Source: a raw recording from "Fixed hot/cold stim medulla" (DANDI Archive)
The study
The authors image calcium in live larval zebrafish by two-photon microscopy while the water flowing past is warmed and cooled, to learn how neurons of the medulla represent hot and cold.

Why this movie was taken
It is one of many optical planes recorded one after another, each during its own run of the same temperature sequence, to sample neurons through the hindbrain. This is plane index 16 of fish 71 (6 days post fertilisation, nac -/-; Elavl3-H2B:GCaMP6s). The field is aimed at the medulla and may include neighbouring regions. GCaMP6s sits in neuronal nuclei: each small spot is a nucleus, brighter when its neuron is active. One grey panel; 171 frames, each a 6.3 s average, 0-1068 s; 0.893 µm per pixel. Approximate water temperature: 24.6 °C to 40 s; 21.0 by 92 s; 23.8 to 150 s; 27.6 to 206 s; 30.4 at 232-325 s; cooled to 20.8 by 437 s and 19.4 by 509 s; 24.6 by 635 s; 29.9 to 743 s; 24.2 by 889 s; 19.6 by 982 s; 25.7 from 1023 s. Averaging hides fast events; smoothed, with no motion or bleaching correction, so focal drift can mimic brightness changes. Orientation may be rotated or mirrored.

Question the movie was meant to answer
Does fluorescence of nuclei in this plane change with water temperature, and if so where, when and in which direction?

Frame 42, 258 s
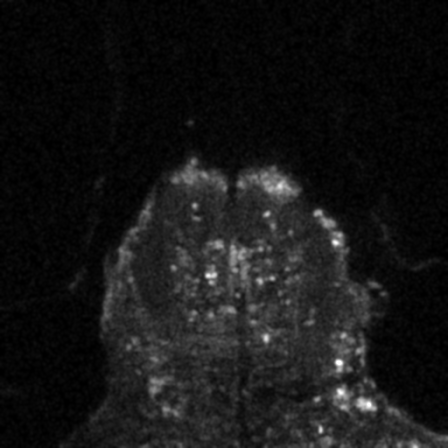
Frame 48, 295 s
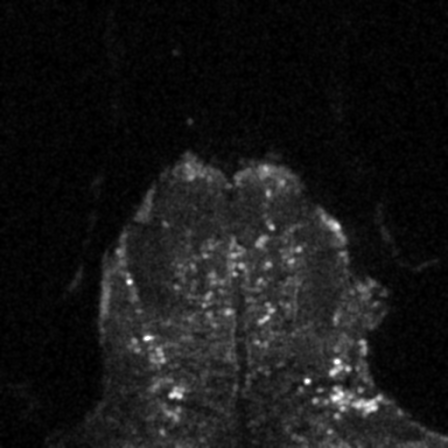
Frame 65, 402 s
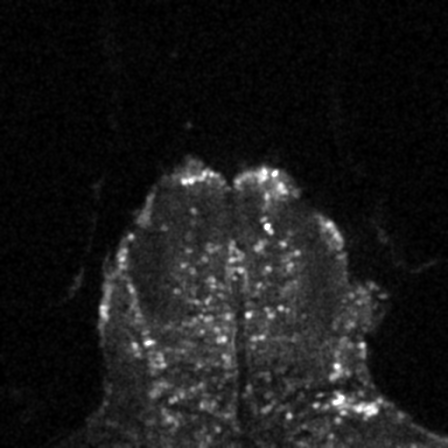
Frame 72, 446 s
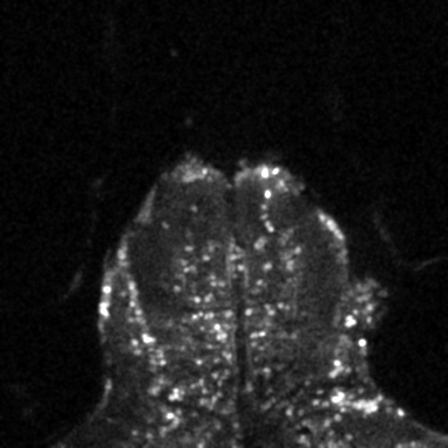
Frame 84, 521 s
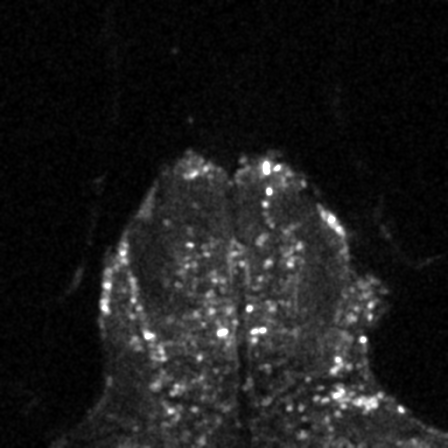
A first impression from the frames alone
A single neuron lights at about 26 °C on three separate warmings and fades on the warm plateaus. Seen: the nucleus is dark in the crowded layer at 119-157, 540-572 and 1005-1030 s in cooler water. It is bright at 163-188 s, from 653 to about 691 s, and from 1037 s, each time near 26 °C, while its neighbours hold. It is lost by 201 s and about 729 s while the water is warm and steady. It remains visible at 1068 s, when the layer has partly changed. Inference: a rare adapting warming-onset neuron. Three repeats in one layer make this the strongest upward response to warming in the plane.

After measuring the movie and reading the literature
Edge neuron switches on near 26 °C
In one living fish larva, a single neuron at the edge of the brain brightened on all three occasions when the water warmed to about 26 °C, then dimmed although the water stayed warm, but it may also have lit once during cooling.

The question was whether one nucleus on the brain's lateral margin answers warming, or is merely brought in and out of view by focal jumps. Two necessary controls do not exist here: no tail movement and no z-stack. One available control is mixed: a spot within a pixel of the same place also lights at 395 s during cooling through about 25.4 °C, on one of two cooling passes.

What is seen is solid. The nucleus sits at 45 ± 3 when dark and rises to 183 at 169 s, 211 at 653 s and 171 at 1042 s, on 3 of 3 warmings to about 26 °C, while tissue beside it stays flat. None of 160 circular shifts of its trace gives steps as large. The plane does jump between layers, and the 653 s onset falls on a jump; the other two do not. Bright frames have dark partners that match in layer as closely as the next frame, over the field and in a ring round the cell. Layer predicts none of its in-layer variation over the field (r = 0.005), and a little locally (r = 0.21).

What drives it is inferred. Delay from ramp start varies from about 13 to 43 s, whereas nominal temperature at onset is 25.6-26.4 °C, and a fast rise from 20.5 to 25.6 °C leaves it dark at 1011-1030 s. This suggests a rough level requirement plus adaptation. Yet it is dark at 201-226 s in still warmer water, partly relights at 232-276 s on the 30.5 °C plateau, and its third event begins after the ramp has ended. A strictly warming-onset cell is therefore not shown.

The cell is not alone, but a population is not established. The mirror-margin nucleus jumps in the same frames on 2 of 3 warmings, having been already bright before the first. In plane 14 of the same fish, the three spots passing the screen all lie on the left margin. However, the number of passing spots is no greater than under time shifts (27-30% of shifts match it), and two of the three are confounded with layer. Fish 62 gives a hint, fish 85 nothing.

Processing: 6.3 s averaging hides fast bursts, and limits onset timing to one frame; display clipping hides the peak heights. Neither averaging, 1.3 px smoothing nor fixed contrast could create three local, flat-neighbour events. Lack of motion correction could, through depth, and that is what the layer tests address.

The record contains no results. The nearest paper opened, PMC8456632, is behavioural. Adapting heat-activated hindbrain neurons are, from memory, already described, but those papers could not be opened. This is best read as one well-isolated example of a known kind.

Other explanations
1. Arousal or movement-linked activity more likely in warm water: about 15%. For: 182 s dip, 232-276 s partial events, 395 s cooling event, partial bilateral co-activity. Against: 0 of 160 shifts match. No tail recording supplied.
2. Narrow band tuning near 25-27 °C in either direction: about 8%. For: 395 s event. Against: N1 stays 180-220 up to 29.7 °C at 653-697 s; the second cooling pass is dark, although focus there is doubtful.
3. Focal drift: about 5%. The 653 s onset coincides with a layer jump; the 163 and 1036 s onsets do not. Whole-field r = 0.005, local ring r = 0.21. Sub-layer drift is not fully excluded.
4. Temperature effect on indicator brightness: under 2%; neighbours stay flat and N1 fades at constant temperature.

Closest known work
Nearest paper opened: PMC8456632 (by keyword): thermal modulation of larval zebrafish swimming. Same animal and sense; behaviour rather than neurons. It cites Haesemeyer et al. 2018. What would be left as new relative to it is the single-cell trace; that is not evidence of novelty.
PMC13121368 (by keyword): brain-wide activity mapping with acoustic stimuli; thermal navigation only by citation.
Not opened: PMC10849091 (Palieri et al. 2024, preoptic area and dorsal habenula), not in the open collection; Haesemeyer et al. 2018 (brain-wide heat circuit), tried as PMC6078804 from memory, not available. From memory only, the latter describes adapting and sustained heat-ON cells including in the hindbrain: the same general kind, with laser heat; I cannot say whether margin cells near 26 °C are reported.
PMC13171105 (abstract only): cold-selective lamina I projection neurons in mouse; opposite sign.

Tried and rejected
Margin population: not established. Screen counts are 2 of 335 and 3 of 347 by the final count, with as many or more in 30% and 27.5% of circular shifts. All 3 plane 14 spots lie within 15 px of the edge (base rate 0.18, hypergeometric p = 0.006), but that location test was chosen after seeing the map. Two of those spots are strongly predicted by layer (r = 0.84, 0.85), the third r = 0.49. Focus artefact for N1: rejected as main cause. Field-wide brightening: rejected. Uniqueness of N1: rejected. Spots (212,316) and (241,335) step with layer jumps. Nucleus (192,152) follows N1 in-layer (r = 0.92) but is dim there and bright mainly in the other layer at other times. Tracking N1 into plane 14: failed, correlation 0.54-0.76 with inconsistent shifts. Fish 85: no convincing match.

